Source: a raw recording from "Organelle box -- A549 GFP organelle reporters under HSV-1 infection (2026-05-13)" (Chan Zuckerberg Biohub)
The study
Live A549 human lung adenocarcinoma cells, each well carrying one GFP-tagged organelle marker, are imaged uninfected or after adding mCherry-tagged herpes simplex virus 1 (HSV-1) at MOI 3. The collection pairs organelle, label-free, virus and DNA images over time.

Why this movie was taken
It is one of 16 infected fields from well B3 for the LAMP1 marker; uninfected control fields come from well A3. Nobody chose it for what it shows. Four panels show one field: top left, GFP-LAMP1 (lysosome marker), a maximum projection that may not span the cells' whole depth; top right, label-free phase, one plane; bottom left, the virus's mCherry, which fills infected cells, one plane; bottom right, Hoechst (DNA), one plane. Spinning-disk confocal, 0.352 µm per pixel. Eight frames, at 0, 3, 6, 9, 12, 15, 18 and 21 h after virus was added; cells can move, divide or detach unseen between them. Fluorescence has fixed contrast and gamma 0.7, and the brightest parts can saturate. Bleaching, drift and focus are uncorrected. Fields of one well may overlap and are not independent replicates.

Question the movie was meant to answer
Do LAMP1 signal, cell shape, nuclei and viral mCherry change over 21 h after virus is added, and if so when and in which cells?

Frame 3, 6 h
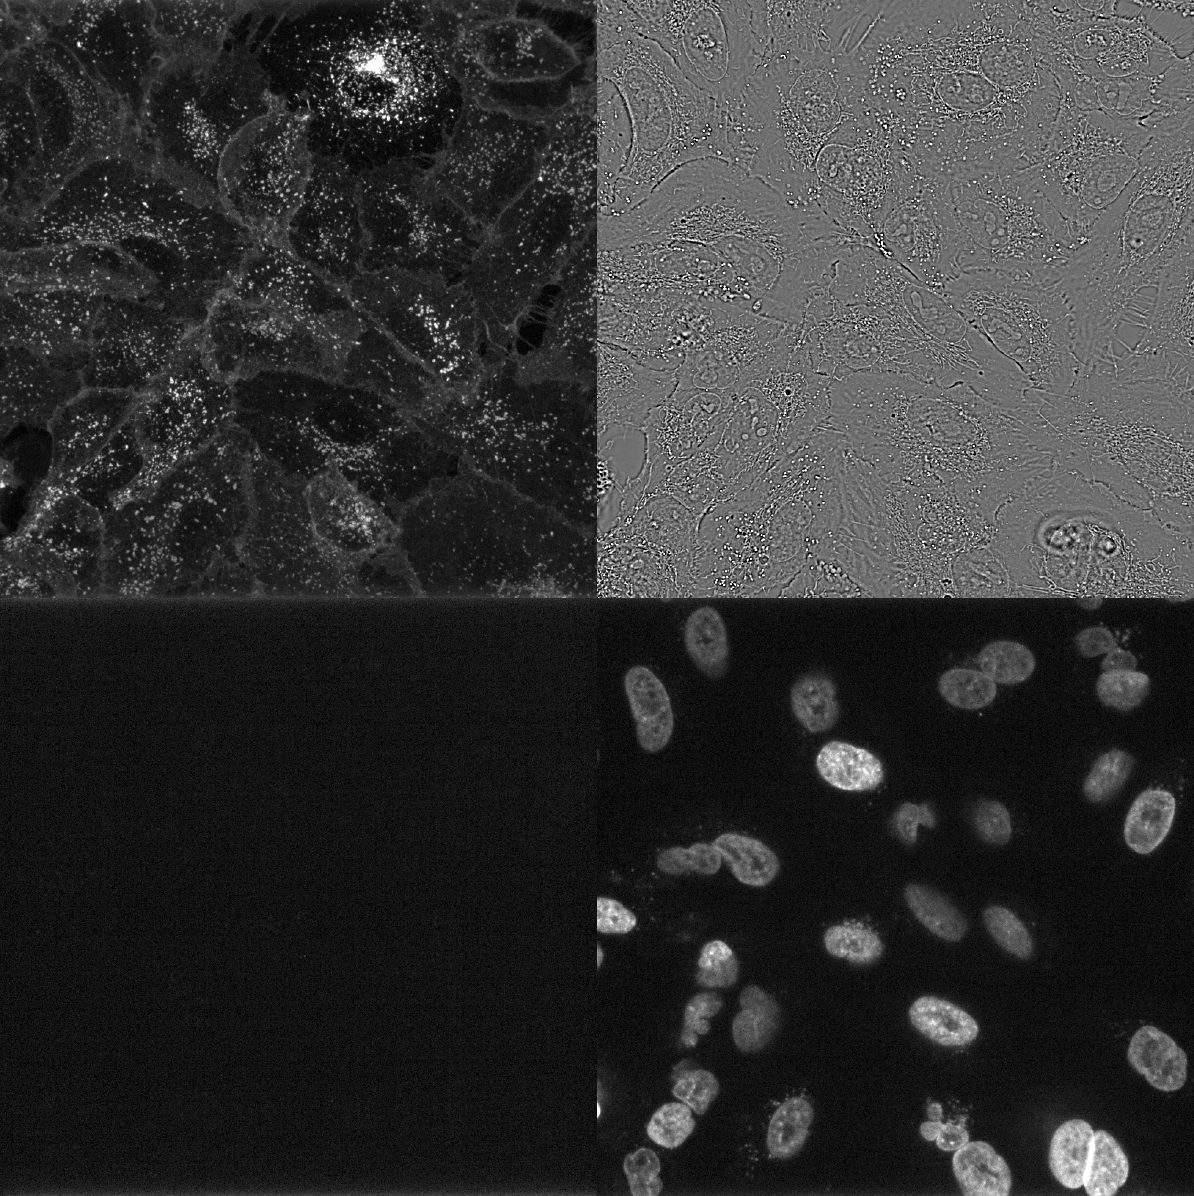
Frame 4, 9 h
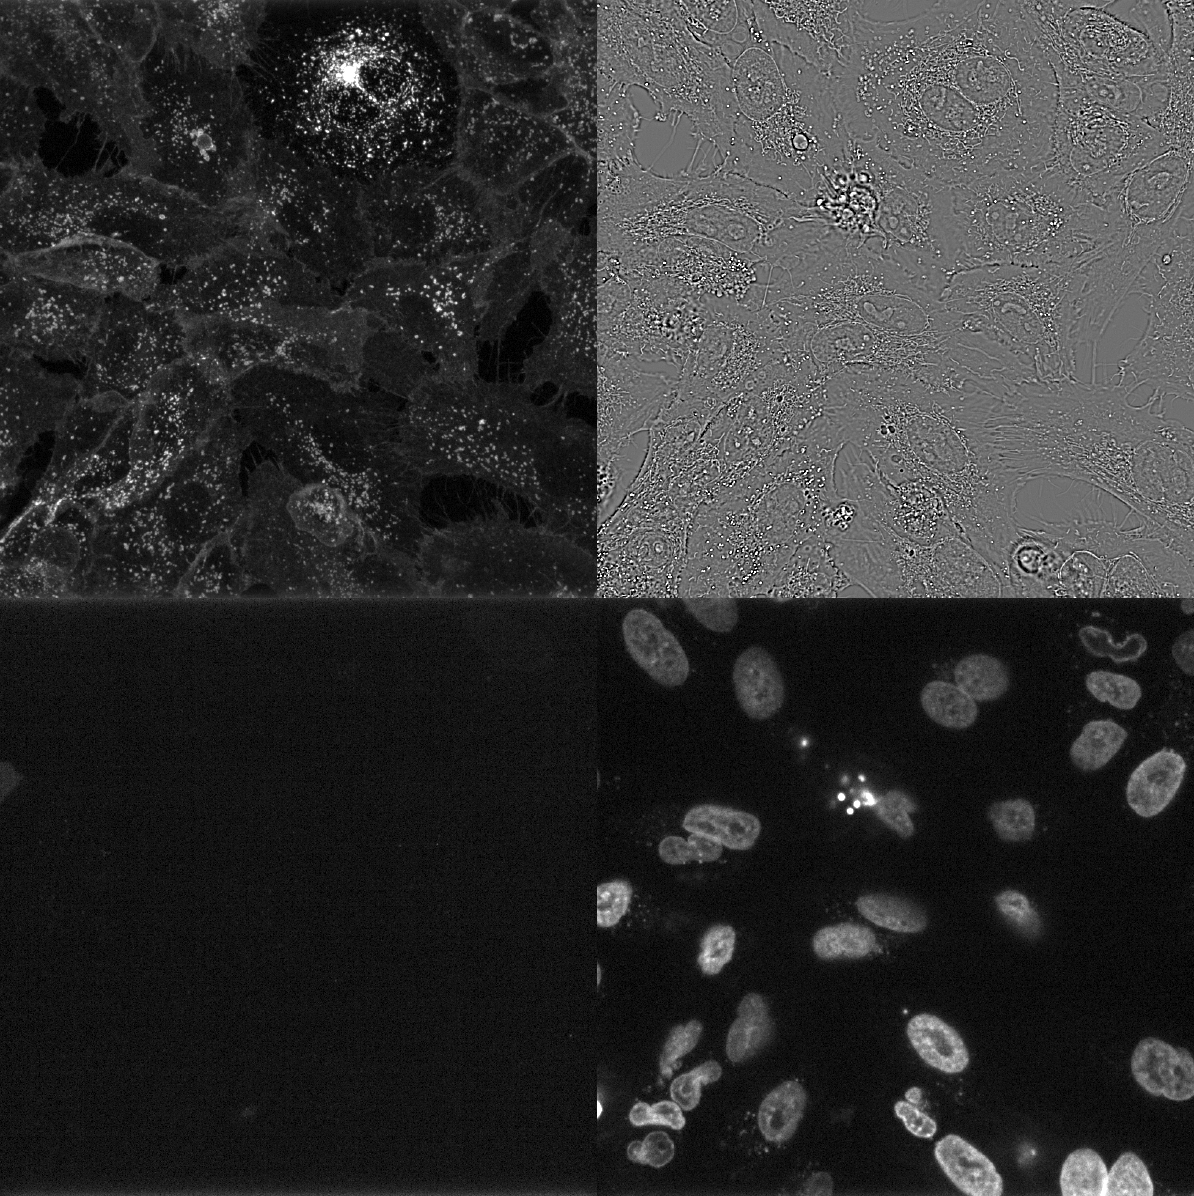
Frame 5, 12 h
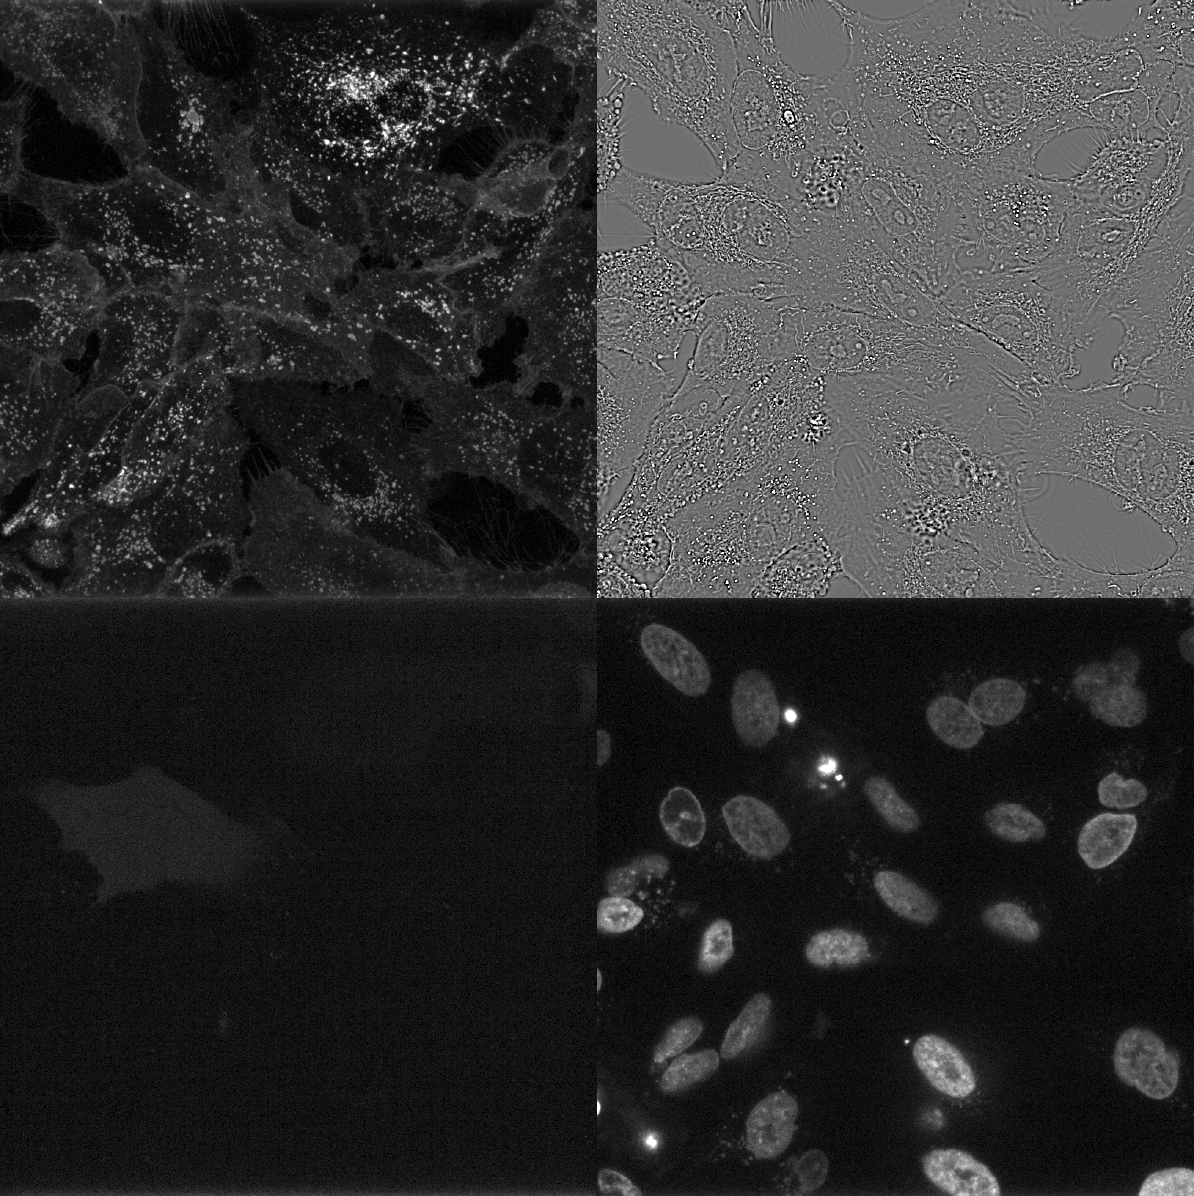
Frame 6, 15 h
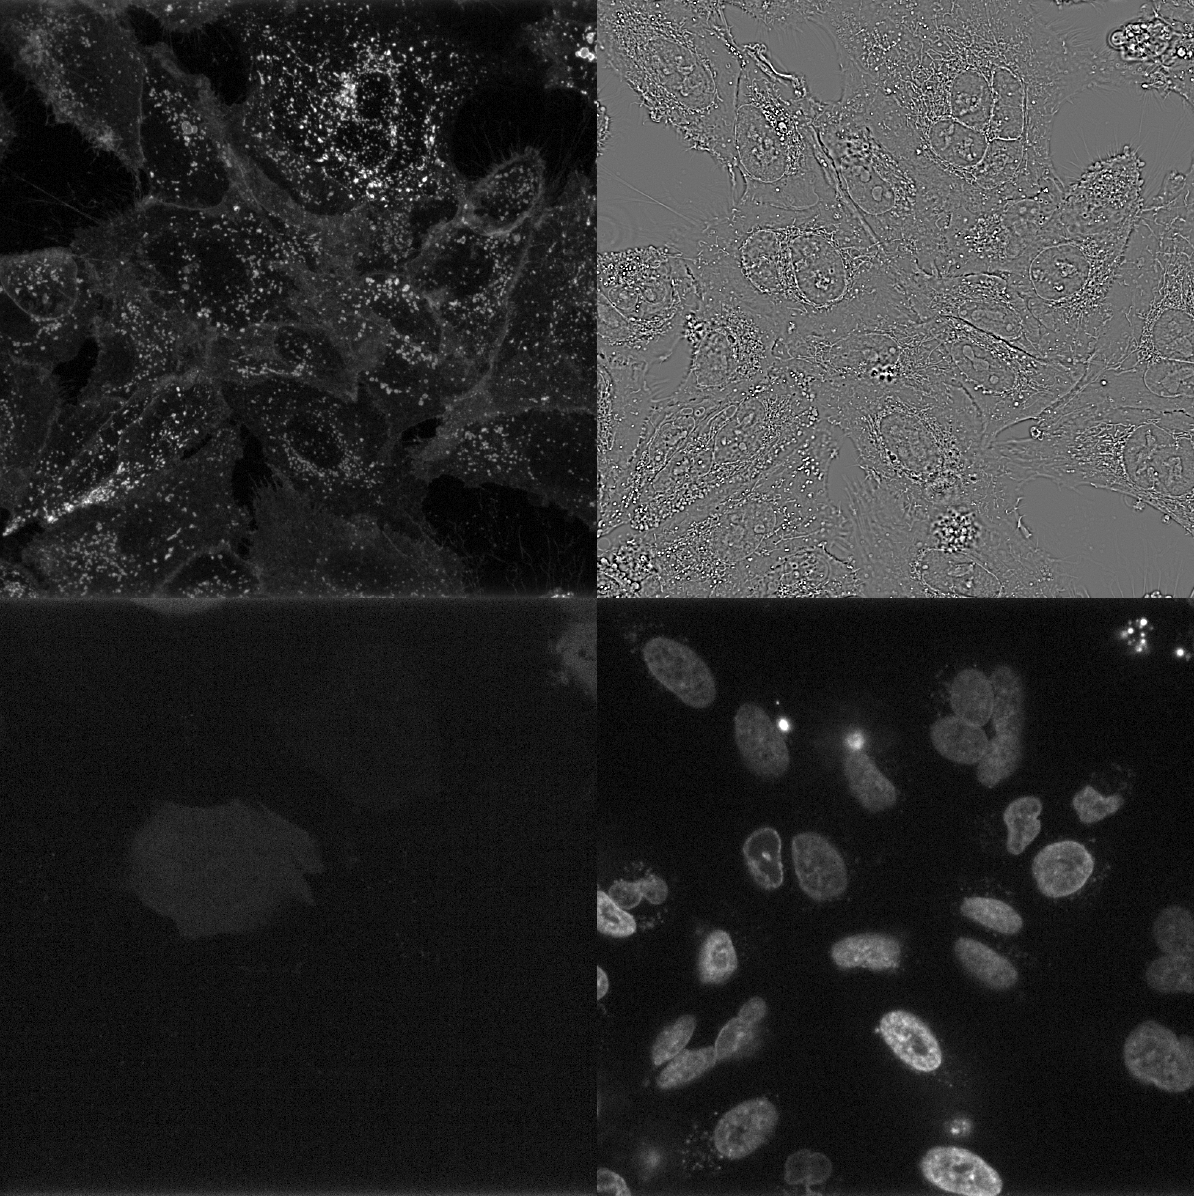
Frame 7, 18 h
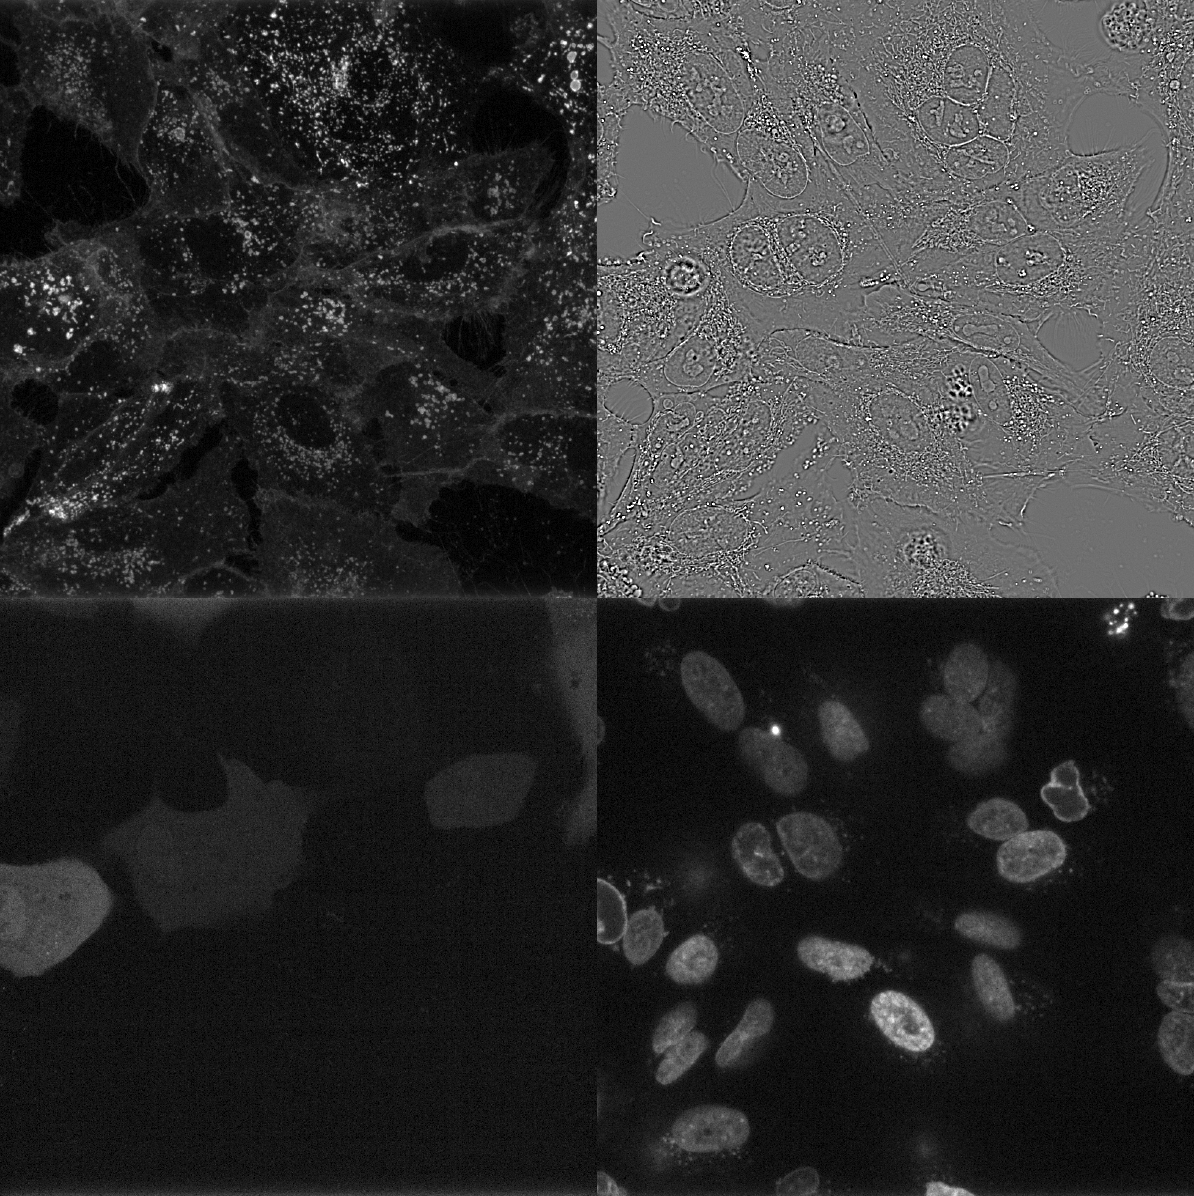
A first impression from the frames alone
Probable virus-associated fusion mixes lysosomes, surface LAMP1 and mCherry before nuclei gather. Seen: until 9 h this cell has very bright lysosomes inside a dark peripheral zone with a clear border. At 12 h the dark zone and border are gone on the neighbours' side, bright lysosomes are scattered into their territory, and one faint, even mCherry level covers the area. By 15 h two further nuclei abut the original pair. Inference: the dark zone filled as surface LAMP1 from a neighbour diffused in, so membrane, organelles and cytosol would all have mixed within 3 h, with nuclei following over the next 3 h. The unusual pre-existing label makes it a chance content-mixing assay. Established: some HSV-1 gB/gK variants fuse cells extensively; this virus's genotype is not given.

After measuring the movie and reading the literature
One infected cell group fuses and gathers nuclei
In one herpes-infected culture of human lung cells, a two-nucleus cell with unusually bright lysosomes apparently fused with an infected cell group beside it between 9 and 12 hours, sharing virus-made red protein and lysosomes while its nuclei were still apart, and four nuclei were clustered by 15 hours.

What cannot be tested comes first. There is no z-stack, membrane dye, fusion block, virus genotype or uninfected mixing assay here, so the opening of membranes and the virus as cause are inferred. The full sequence below is one event, in 1 of 4 infected fields of one well.

A binucleate cell with very bright LAMP1-positive lysosomes has, until 9 h, a clear edge in GFP and phase and no viral mCherry. A cell to its upper right, with a horseshoe nucleus, is faintly positive at 9 h (+3.0 grey, noise up to 0.9); its other measured neighbours are at background.

At 12 h the edge on that side is gone. mCherry forms a step-free plateau (+2.9 to +4.4) over about 85 µm, across the old border. Bright lysosomes reach beyond it: rightward bright pixels at 90-120 px are at most 0.39% before and 1.36% at 12 h, above every earlier sector (0.47%) and above an unmixed bright cell in B_3_11 (0.63%). The nearer band is not distinctive, and the outer signal is gone from that sector at 15 h after the shape changes. The nuclear pair is still about 48 µm from the right-hand cluster; by 15 h two nuclei abut it and stay. mCherry rises over the whole group by 21 h.

Fusion explains this best. Separate overlapping cells, infected to equal levels, remain possible: mCherry and Hoechst are single planes and GFP is a projection, so overlap could mimic part of it. The border lost in single-plane phase and the lasting nuclear cluster argue against that. mCherry did not fall as it spread, so new expression must contribute. Surface-LAMP1 diffusion fits in direction only and projected puncta haze could produce it.

In B_3_7 two touching cells go from about 43 and 244 (linear mCherry) to about 175 and 196 within 3 h, the bright one dimming. Their nuclei stay apart to 21 h, so nuclear gathering followed in 1 of 2 mixing events. Of five unequal touching pairs picked by eye, four kept a step for at least 3 h; the B_3_11 bright-LAMP1 cell never mixed. Two uninfected fields show no such gathering by eye but are weak controls, and automated clustering did not discriminate.

No paper accompanies the record. HSV-1 fusion is called rare and is strain dependent (PMC5962101, PMC10675736). The nearest live work is SARS-CoV-2, where nuclei cluster soon after fusion (PMC11166935). What is left as new is one HSV-1 example in which lysosomes and cytosol cross before nuclei meet.

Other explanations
1. Overlap or crawling of separate cells, independently infected to the same level (about 10%). For: 3 h gaps; mCherry and Hoechst single planes, so thickness and overlap are unresolved; GFP a projection that can superimpose cells; level not diluted. Against: step-free plateau, border lost also in single-plane phase, puncta beyond it, tight nuclear apposition for at least 6 h, common rise at 21 h.
2. Fusion not caused by virus (about 5-10% if fusion is accepted). For: the cell was binucleate at 0 h; controls contain touching nuclei; automated cluster counts do not separate infected from control. Against: the group includes the mCherry-positive cell; the second event is between two positive cells.
3. Lysosome dispersal without fusion (under 3% as sole cause). Could explain later scatter and dimming (saturated pixels 356, 112, 83, 14 at 9, 12, 15, 21 h), not shared mCherry and four gathered nuclei.
4. Bleed-through, drift, vignetting (under 1%).
5. For surface LAMP1 only: puncta haze in the projection, or field-wide GFP change. Not excluded.

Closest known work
Nearest: PMC11166935 (opened, passages): live label-free SARS-CoV-2 in U2OS; nuclei cluster quickly once cells start to fuse, with organelle redistribution. Same: live fusion, nuclear gathering, organelle rearrangement. Differs: virus, cell line, no labelled lysosomes crossing from one cell.
PMC10675736 (opened, passages): HSV-1 HB94 forms syncytia with closely gathered nuclei, HN19 only a small portion of fusion; fixed cells. Same: strain-dependent HSV-1 fusion. Differs: no live order, no organelles.
PMC5962101 (opened, passages): fusion rarely occurs in HSV-1 infections; gB, gK, UL20, UL24 variants are syncytial; wild type fuses with salubrinal. Endpoint assays.
PMC13556964 (opened, passages): review of syncytium-forming HSV-1; no live order of mixing in passages read.
PMC10892784 (not opened): hyperfusogenic HSV-1 ANG gB.
Left as new: one HSV-1 example, in A549, of a lysosome-cytosol-then-nuclei order.

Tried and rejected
Automated counts of touching nuclei: clusters of >=4 per frame 0-3 in controls, 0-4 in infected; over-segmentation and dying cells make it uninformative. mCherry dilution: level did not fall, not used as evidence. Inner-band (60-90 px) lysosome measure: not distinctive against earlier frames. Surface-LAMP1 diffusion: direction fits, magnitude too small to claim. General sequence of mixing then nuclear gathering: fails in B_3_7, 1 of 2 events. Searches for lysosome mixing in virus syncytia found nothing close.

